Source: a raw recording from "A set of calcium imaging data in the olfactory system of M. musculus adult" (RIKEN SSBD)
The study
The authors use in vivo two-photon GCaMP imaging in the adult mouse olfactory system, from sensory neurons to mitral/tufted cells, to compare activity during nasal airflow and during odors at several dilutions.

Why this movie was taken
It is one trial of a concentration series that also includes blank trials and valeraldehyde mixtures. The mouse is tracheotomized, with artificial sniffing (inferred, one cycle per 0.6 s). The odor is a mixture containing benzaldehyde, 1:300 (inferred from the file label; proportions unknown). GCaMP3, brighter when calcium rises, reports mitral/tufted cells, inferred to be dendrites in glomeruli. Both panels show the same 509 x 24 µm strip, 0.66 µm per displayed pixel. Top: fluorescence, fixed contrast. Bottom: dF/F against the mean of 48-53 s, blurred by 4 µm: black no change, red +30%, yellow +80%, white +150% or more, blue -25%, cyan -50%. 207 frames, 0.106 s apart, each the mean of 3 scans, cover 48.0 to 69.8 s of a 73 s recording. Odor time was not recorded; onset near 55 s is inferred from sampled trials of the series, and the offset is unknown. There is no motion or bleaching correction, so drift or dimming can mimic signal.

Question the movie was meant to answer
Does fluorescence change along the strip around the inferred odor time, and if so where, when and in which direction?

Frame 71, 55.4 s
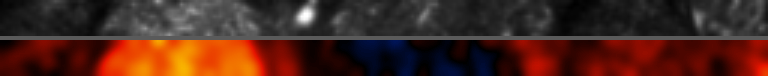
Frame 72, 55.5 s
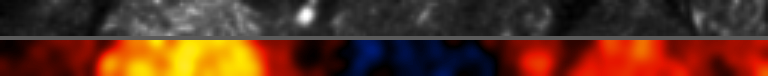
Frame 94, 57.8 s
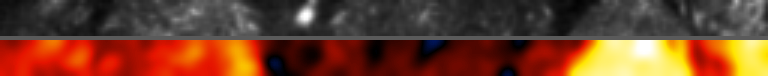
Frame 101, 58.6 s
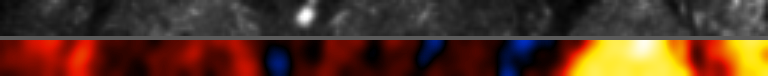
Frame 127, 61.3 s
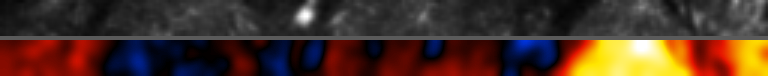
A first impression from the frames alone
A distant small patch copies the rise, silence and return of the first glomerulus, not its immediate neighbour. Seen: the patch rises at 55.4-56.0 s, fades with the first, lies below baseline at about 58.6-62 s beside a strongly active second glomerulus, and turns positive from 62.5-63.1 s, reaching roughly 25-30% late. Its sign is opposite to what light spread from the neighbour would give. Known: axons sharing a receptor usually converge on only a few glomeruli per bulb. Inference: it is a similarly tuned glomerulus, a duplicate glomerulus for the same receptor, or a small neuron group linked to the first.

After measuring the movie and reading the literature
Small distant patch roughly follows a large glomerulus
In one strip of one mouse's smell-processing brain region, a patch about 25-35 micrometres wide rises and fades with a large glomerulus about 170 micrometres away, and not with the tissue on either side, in 4 of 4 odor trials, but the full rise, dip below baseline and return above it occurs in 2 of 4 and is not an exact copy.

Tests that would name the patch could not be run: there is no odor panel, depth stack, receptor tag, clean blank or second mouse. One test that could be run came out against a true copy.

Mitral and tufted cells sample glomeruli, each normally fed by one receptor. The first reader saw a small patch behaving like a distant glomerulus (G1) and unlike its neighbour (G2). In this movie the patch rises to +76%, dips to -25% and ends near +40%. At 60-61.7 s it is at -20% while G2 is at +325% and the tissue on its other side at +10%. Light spread cannot do this.

Over whole trials the patch follows G1 in 4 of 4 odor movies (0.94-1.00), the tightest of 21 region pairs. Elsewhere in the strip, outside G1's flank and the patch margin, the minimum correlation is 0.2 or less. The dip during odor is clear in 2 of 4, the return above baseline occurs in 2 of 4, and this movie alone has a deep dip followed by a return.

Against copying: the dip is deeper than G1's in both benzaldehyde trials, and the return is later here (-4% against +28% at 62.3-63.3 s). No positive mix of G1 and neighbouring signals reproduces the dip, and residuals exceed baseline scatter in 3 of 4 odor trials. After odor, the patch resembles its left neighbour more than G1 in benzaldehyde 1:100 (0.98 against 0.37) and about equally in two others. Sniff phase and dose dependence, which seemed to link it with G1, are partly shared by other regions. The blank shows a strip-wide rise, so absence without odor is not shown. Fast fluctuations show no private link.

Display averaging (3 scans), 4 µm blur, gamma and cropping could alter size and amplitude, and the strip cannot show the patch's full shape. They cannot create a negative signal beside bright G2: the gray panel, which lacks that blur, shows it with and without registration and in separate sniff cycles. An F0 referenced to 48-53 s sets where 'below baseline' lies.

Seen: a separate responding unit with a course similar to G1. Inferred: a small glomerulus, its edge or its M/T processes, similarly but not identically tuned (about 65%). Untested: receptor, wiring and cause of the dip. A local duplicate now stands near 8%. Matched local duplicates are described in PMC6265328, mainly in mutants, and falling M/T output at high dose in PMC11908152. What remains is one example in one field, of modest interest.

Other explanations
1. Two unrelated sensitive glomeruli share a generic strong-odor pattern. This is the likeliest form of the main reading (about 50 of its 65%). For: mismatched dip and return; non-monotonic M/T responses are common (PMC11908152). Against: nothing decisive.
2. Local duplicate of G1's receptor (about 8%). For: distance and size. Against: residual shape mismatch in 3 of 4 odor trials; duplicates rare in normal mice.
3. Functional microdomain at the edge of the mid glomerulus (about 15%). For: adjoins it, shares its strong sniff rhythm and its post-odor course. Against: dark rim in some baselines.
4. Tufted-cell somata or dendrites serving an out-of-plane glomerulus (about 12%). For: ring of bright spots. Against: dark centre responds as strongly as the ring, though out-of-focus light could do that.
5. Light spread, drift, dimming or scaling (under 3%). Against: opposite sign to G2; unregistered data agree.

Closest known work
Nearest opened: PMC6265328: local duplicate glomeruli and functional microdomains with matched odor tuning; duplicates on average 152.9 µm apart in OMP-null mice; heterogeneous glomeruli 4.8% in OMP+/- and in OMP+/+ OMP-GCaMP3 mice; 1.05 M72 glomeruli per hemifield in OMP+/-. Same: small nearby unit with similar responses. Differs: sensory axons, odor panel, receptor tags. What is left as new: only one example of similar time courses in M/T signal at a distance, without proof of common receptor.
PMC11908152 (opened): M/T glomeruli whose response falls at high concentration, nearly half of them. Same cell class and effect; differs: amplitude, no matched pair.
PMC7073388 (opened): homologous medial and lateral glomeruli, similar timing, different sniff locking in M/T cells. Differs: identified receptors.
PMC8059884 (opened): diverse transient and suppressive drive to M/T glomeruli.
PMC3578271 (opened): juxtaglomerular cells match their nearby glomerulus.
PMC9352350 (opened): neighbouring glomeruli answer to structurally similar odorants.
PMC4585128, PMC7335155: seen in search only.

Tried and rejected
Motion: registered and unregistered agree. Offset: no effect on sign. Light spread: spatial profile against it. Temporal smoothing: whole-sniff means without overlap give the same correlations. Mixing of G1 with neighbouring neuropil: fails to make the dip, which withdraws my earlier suggestion that mixing explains it.
Withdrawn as evidence: (a) pre-odor sniff phase moves with G1 over five trials (r 0.98), but also with the right region (0.88) and G2 (0.68), so it is largely a common trial effect; (b) larger response at weaker dose, which G2 and the right region also show; (c) the blank, where most regions rise together.
Fast residual fluctuations: patch-G1 -0.14 to 0.54, not specific, so no support for a private link.

